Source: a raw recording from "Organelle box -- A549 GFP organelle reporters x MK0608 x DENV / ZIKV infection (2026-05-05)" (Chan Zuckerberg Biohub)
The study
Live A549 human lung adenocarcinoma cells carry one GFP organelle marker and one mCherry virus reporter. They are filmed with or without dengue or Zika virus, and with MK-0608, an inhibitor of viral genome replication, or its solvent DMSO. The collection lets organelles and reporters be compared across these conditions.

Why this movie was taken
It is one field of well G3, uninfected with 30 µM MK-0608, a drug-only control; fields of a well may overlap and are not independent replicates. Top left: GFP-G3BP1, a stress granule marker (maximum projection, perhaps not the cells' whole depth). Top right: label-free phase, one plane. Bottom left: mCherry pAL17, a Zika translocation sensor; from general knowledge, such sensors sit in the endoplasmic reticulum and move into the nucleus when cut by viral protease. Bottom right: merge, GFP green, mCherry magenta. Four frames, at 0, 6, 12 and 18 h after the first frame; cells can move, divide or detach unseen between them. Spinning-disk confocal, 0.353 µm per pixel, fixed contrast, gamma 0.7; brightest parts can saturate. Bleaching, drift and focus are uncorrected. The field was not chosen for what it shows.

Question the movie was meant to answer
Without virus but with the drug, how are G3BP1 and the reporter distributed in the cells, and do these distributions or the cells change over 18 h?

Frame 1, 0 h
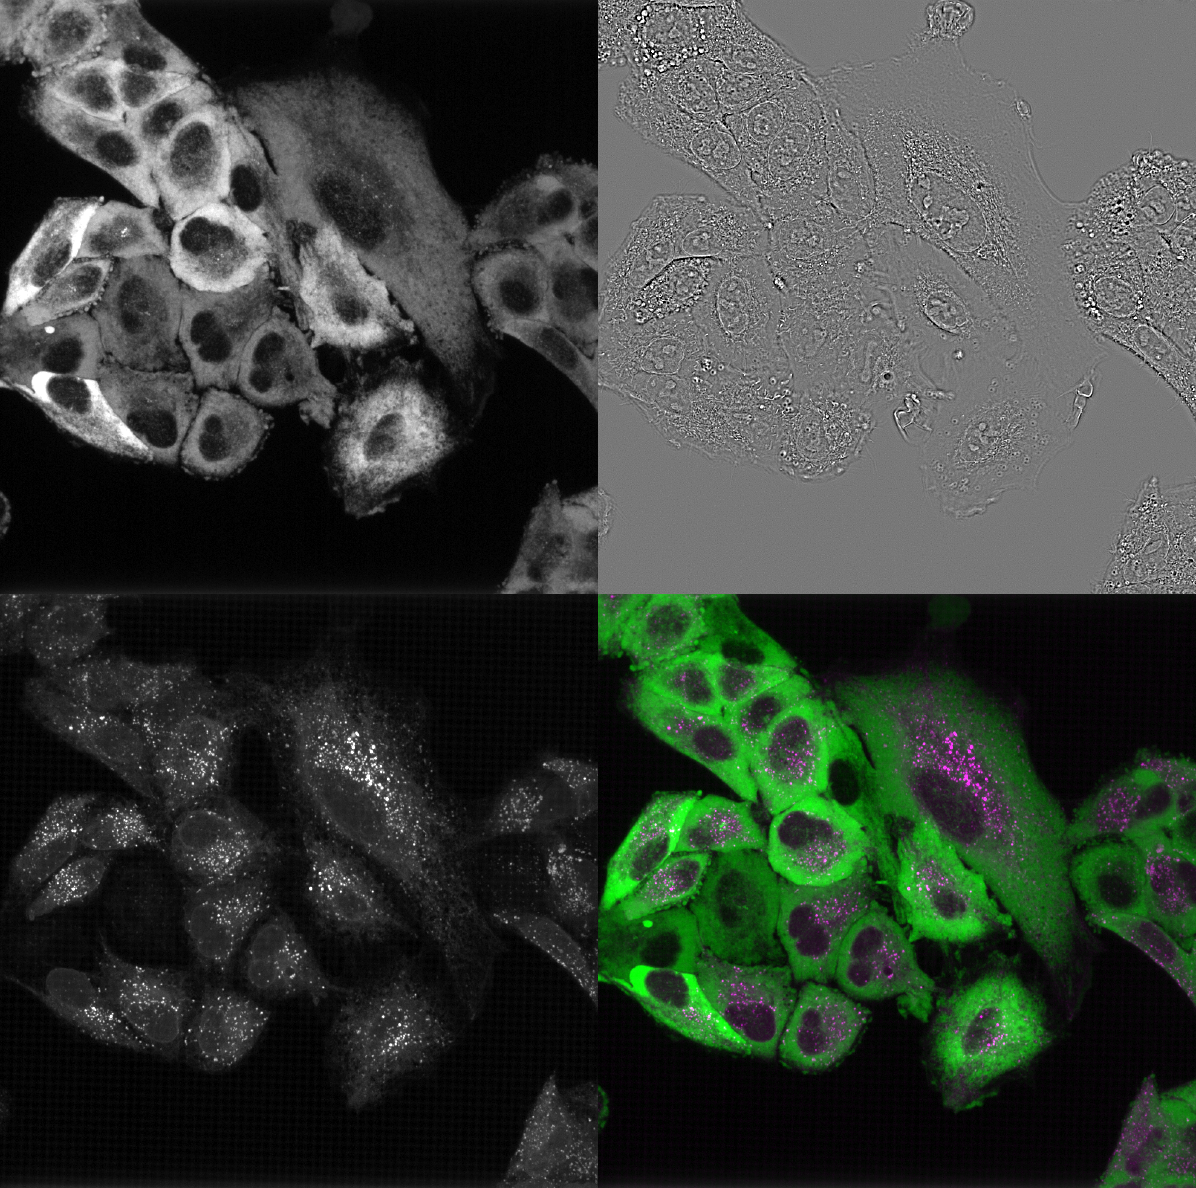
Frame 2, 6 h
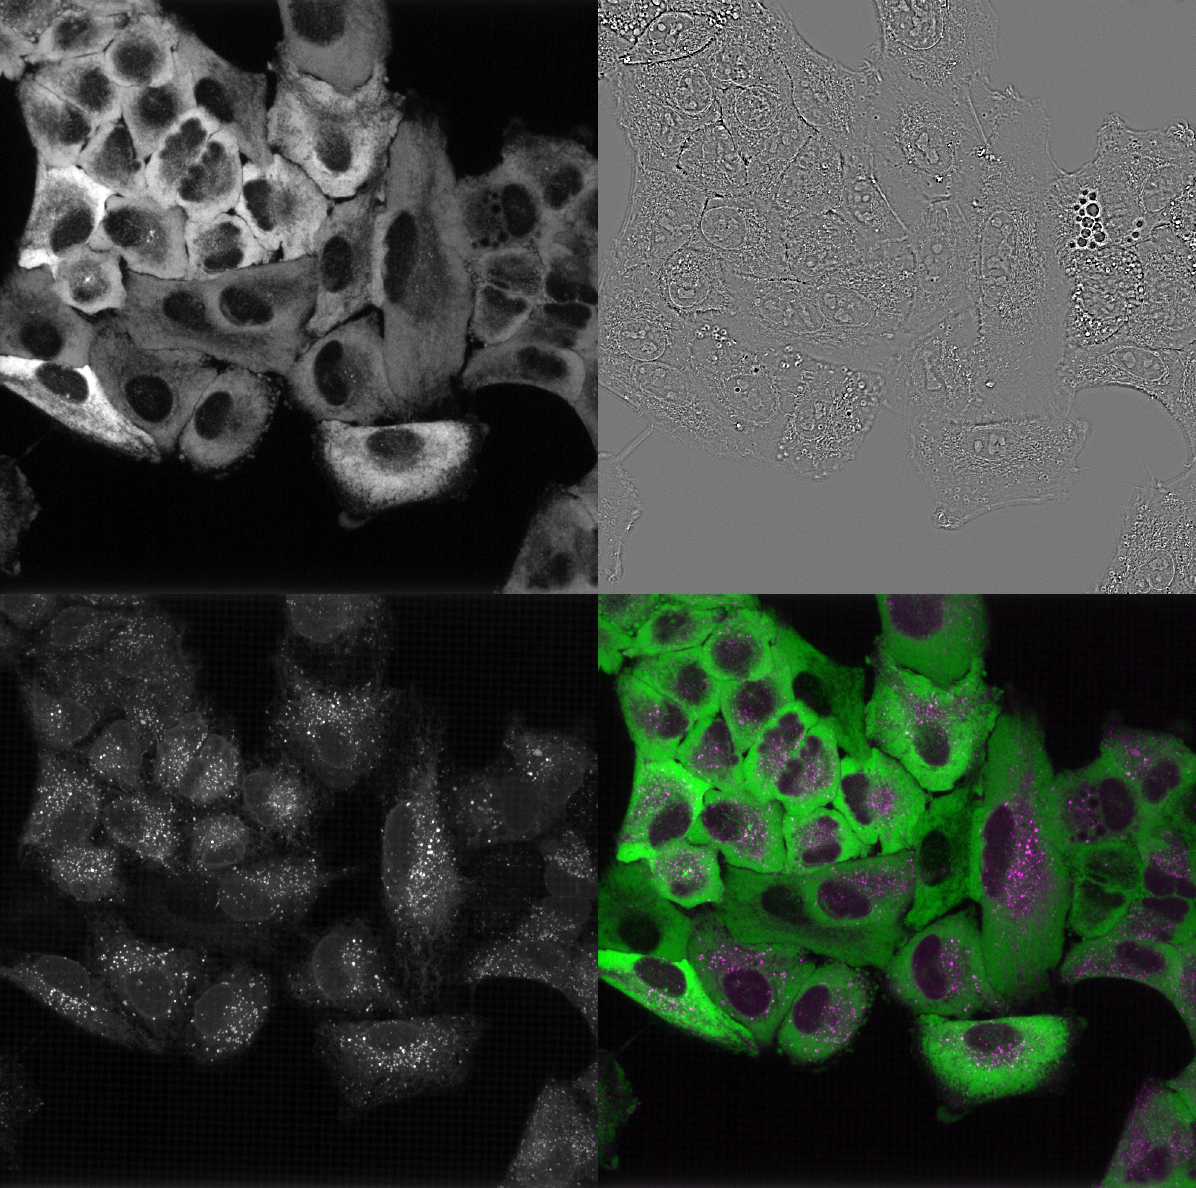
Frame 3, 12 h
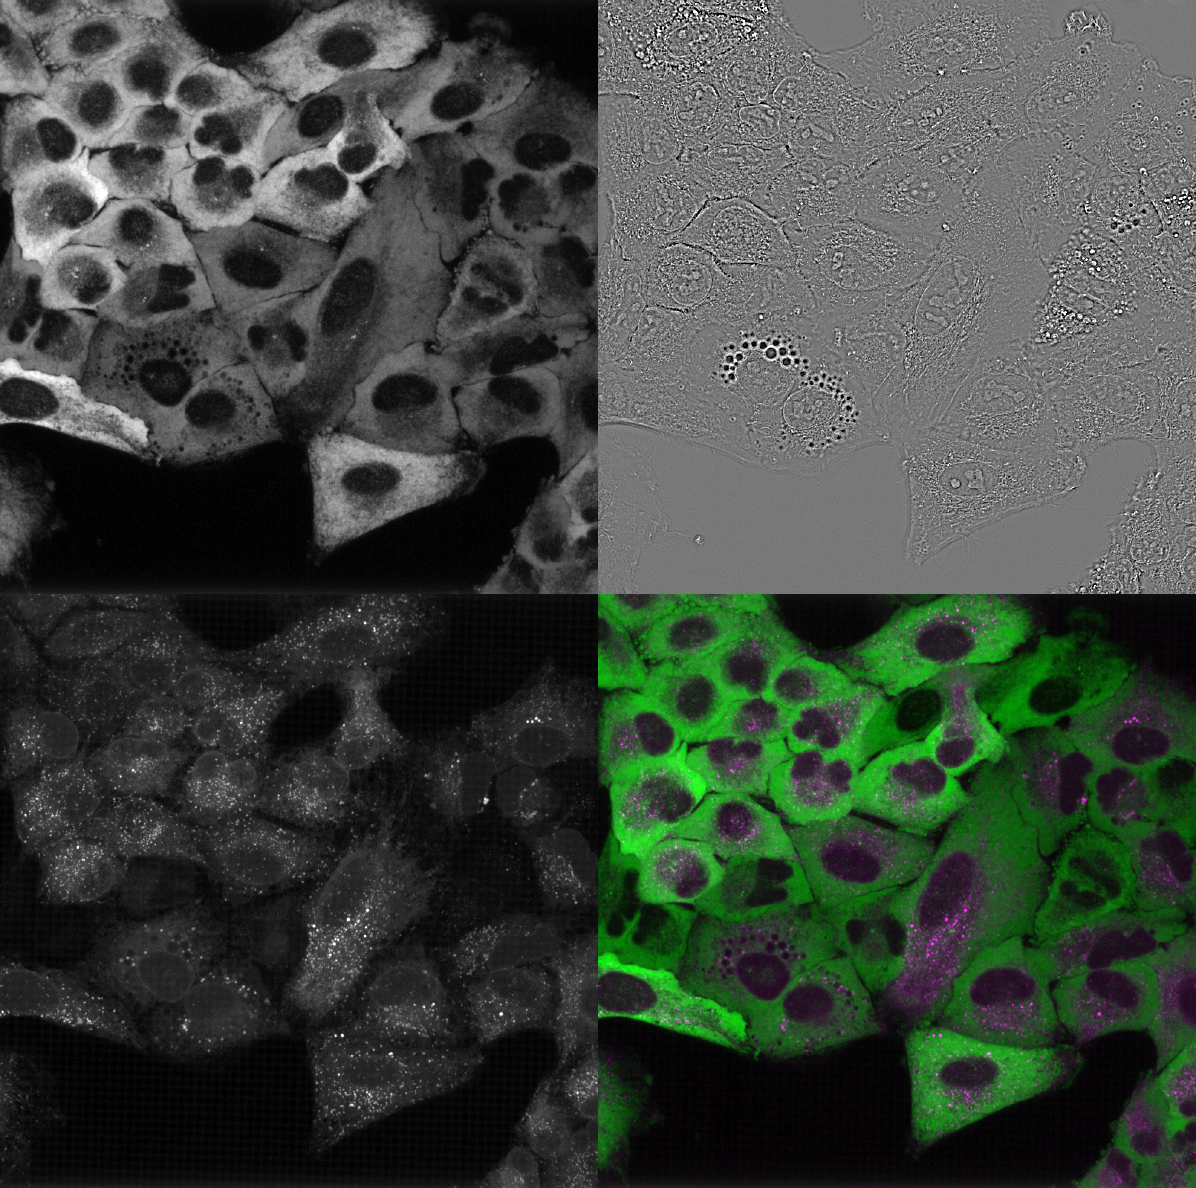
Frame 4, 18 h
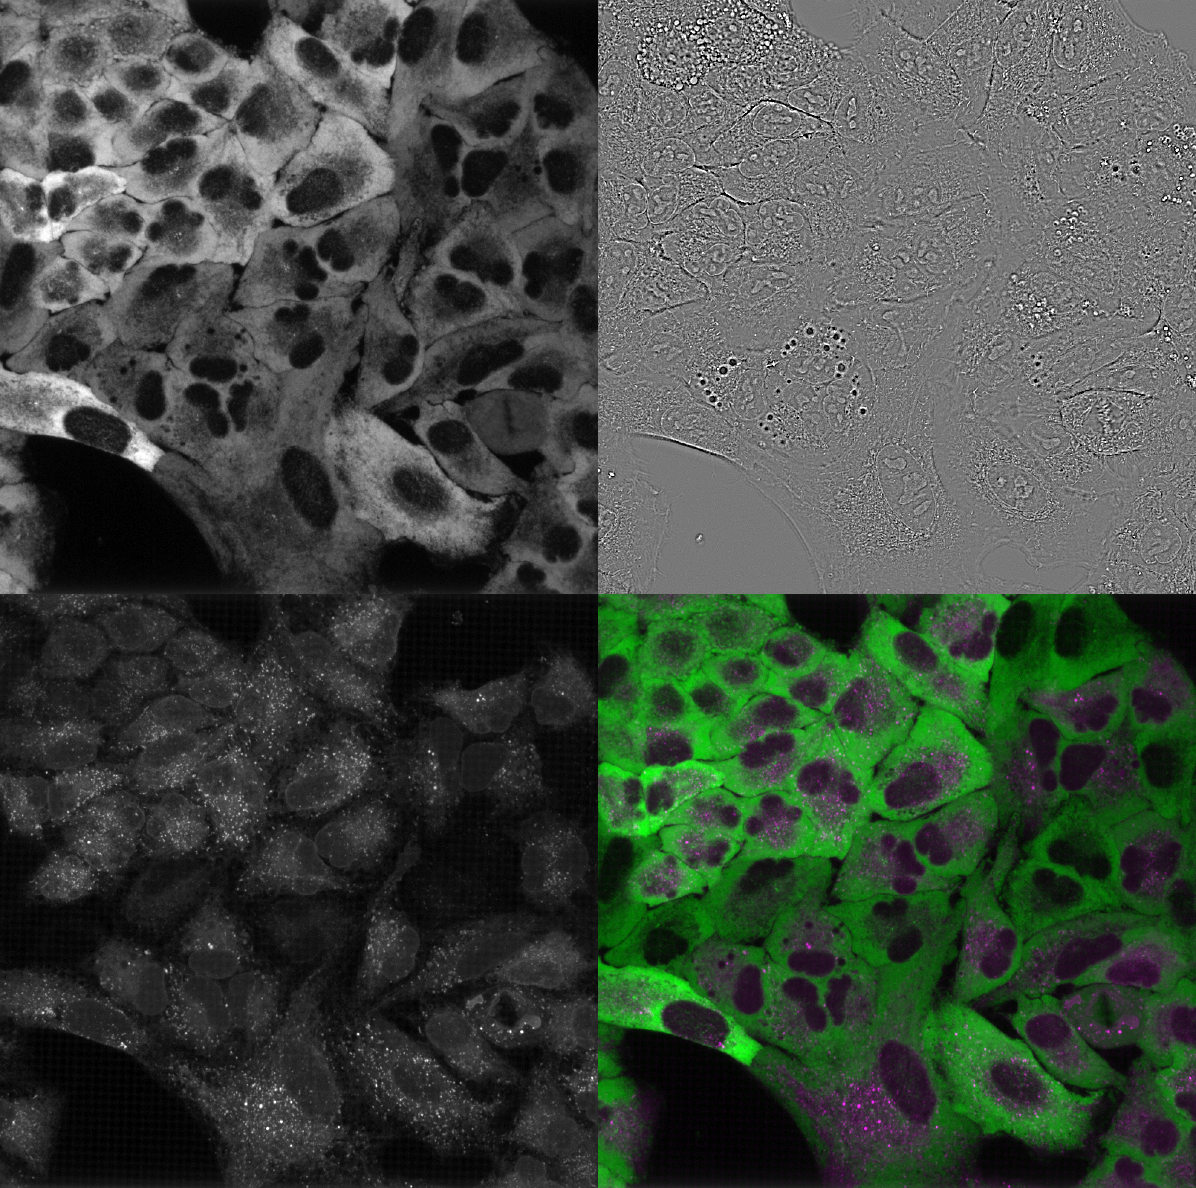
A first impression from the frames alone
Clusters of fluid-looking vacuoles appear at different times in a few cells and then thin out. Seen: round G3BP1-excluding vesicles are few and small in one right-island cell at 0 h, prominent at 6 h and fewer at 12 h. A separate pair of neighbouring lower-edge cells, clear at 6 h, holds perinuclear arcs at 12 h, and at 18 h these are fewer and more scattered. The episodes are unsynchronised and seem to resolve, in cells that remain spread and attached. Known: round vacuoles can be swollen endolysosomes or macropinosomes; lipid droplets also exclude cytosolic proteins, though their high refractive index makes the dark phase contrast less likely. Inference: some cells undergo a transient endomembrane swelling or fluid-uptake episode, perhaps tied to cell history. Two DMSO fields and two other fields of this well lacked such clusters, so a general drug effect is unlikely, but rare drug-sensitive cells are not excluded.

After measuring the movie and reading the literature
Vacuoles fill a few cells, then are shared out
In one uninfected, drug-treated field, 3 of about 30 visible lung cancer cells filled with round vacuoles at some point between 6 and 12 hours, and in two of them the later 'thinning' looks largely like the vacuoles being shared out between daughter cells, with only a partial loss.

What cannot be run comes first: no dye or marker identifies the vacuoles, no phase stack is supplied, division falls in a 6 h gap, and one affected field cannot test the drug.

The vacuoles are real. In 3 of roughly 30 visible cells, round objects with dark cores in reconstructed phase coincide with holes in G3BP1. The upper left cell goes from 2 at 6 h to 32 at 12 h, 20 of them clearly excluding G3BP1; its lower neighbour from 1 to 23, 9 excluding; the right cell has 11 at 6 h, 9 excluding. A whole-field detector that finds these clusters finds none in 20 frames of five other movies.

The first reader's second half, that they thin out, needs narrowing. On the left there are two nuclei at 12 h and four at 18 h. The large-vacuole cell is replaced by two cells with large vacuoles, the small-vacuole cell by two with small ones. The upper cell's 118 µm³ becomes 36.7 + 35.8 µm³, and vacuoles of at least 2 µm go from 9 to 7. Across the field G3BP1-excluding discs hardly fall, 37 to 35. Looser counts show larger falls, 51 to 29 and 42 to 18 in G3BP1 alone. So per-cell thinning looks largely like sharing at division, with a partial and method-dependent loss. The right cluster falls more steeply, but that cell was not tracked.

Dark cores, in frames where nucleoli are bright, favour dilute fluid over lipid; a single plane leaves a defocus sign flip possible. The reporter is raised around vacuoles where G3BP1 is not, which fits an endolysosomal neighbourhood but also perinuclear ER; it is not raised inside them. An apparent loss of reporter puncta did not survive automatic ranking. Cause is untested.

Could processing create it? GFP is a reduced maximum projection with gamma: it can hide or blur small holes, but is unlikely to make dark discs matching an independent phase channel. Single-plane phase can lose vacuoles out of focus, so the loss is less secure than the appearance; phase texture was steady.

The drug remains unlikely: two other drug fields lack clusters, and a small group of 4 appears in the Zika field without drug.

The record is silent. The nearest paper opened describes reversible endolysosomal vacuoles in A549 and other lines, with under 3% of DMSO cells vacuolated, and a review says vacuolization can be spontaneous. What is left as new is two cells whose vacuoles seem to be shared between daughters: modest, and a caution that division can mimic recovery.

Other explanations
1. Lipid droplets, about 12%. For: they exclude cytosolic protein. Against: should be bright in phase at focus, as nucleoli are here; one plane cannot exclude a defocus sign flip. Needs neutral-lipid dye: cannot be run.
2. Rare MK-0608-sensitive cells, about 8%. For: large clusters only in the drug well. Against: 2 other drug fields lack them; small groups occur without drug in the Zika field. Needs many wells: cannot be run here.
3. Swollen ER or other compartment, about 7%. For: mCherry sensor is probably ER-based and raised around vacuoles. Against: cells look healthy and appear to divide.
4. Focus or plane artefact as the cause of appearance, about 3%. Against: the GFP maximum projection shows the holes too, and phase texture is steady over the four frames (MAD 14, 14, 14, 15).
5. True resolution by fusion/fission or shrinkage as the main cause of the left thinning, about 20%; on the right it cannot be told from cell movement.
6. Four 18 h cells are neighbours that moved in, not daughters, about 15%. Against: vacuoles in all four with matching size classes.

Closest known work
Nearest: PMC10803372 (opened, passages). Same: survivable reversible late endosome/lysosome vacuoles in several lines including A549; under 3% of DMSO-treated cells vacuolated at 24 h; most DU145 cells back to normal within 8 h of washout. Differs: chemical inducer, population scoring, no sharing at division in the passages read. Left as new: only two uninduced left cells whose vacuoles seem to be partitioned.
PMC5342458 (opened, passages): review; vacuolization arises 'spontaneously' or after inducers, transient or irreversible; same class, not this case.
PMC9267113 (opened, passages): Jaspine B macropinosome vacuoles in A549; differs by inducer and toxicity.
PMC8610251 (opened, passages): PIKfyve inhibition makes fewer, larger lysosomes; macrophages.
PMC6922317 (opened, passages): lipid droplets and lipid-rich endosomes seen in refractive-index maps; no fluid vacuoles in the passages read.
PMC11274238 (abstract opening only): reversible vacuolation in fish cells from excess serum.
PMC9640912, PMC5850402 (openings only): related flavivirus reporters.

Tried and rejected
Results against or weakening the reading: the first strict detector found no >=2 µm disc at 6 h although large ones are plainly visible, so its negatives are void; replaced by the a check detector, which passes that check. Raw dark-spot counts do not separate this field, and GFP-only holes do not either: 83-121 per frame here, 90-116 in the four other uninfected fields, up to 218 in the Zika field. Loss of reporter puncta as vacuoles appear: hand outlines 7.1 and 7.7 to 2.0 and 3.5 per 1000 px, but automatic zones give one scored cell 3.8, rank 12 of 26, near the field median 4.1, and the whole field also declines (5.8 to 4.4), so not claimed. mCherry inside vacuoles: 60th and 22nd percentile of shifted masks. The rim test of a check included nuclei in its null; repeated properly in a check. Some 12 h objects do not pass GFP exclusion (12 of 32 upper, 14 of 23 lower): small ones are blurred in the reduced GFP projection or are not excluders. Counts use hand-drawn regions, unblinded; volumes assume spheres from one plane.

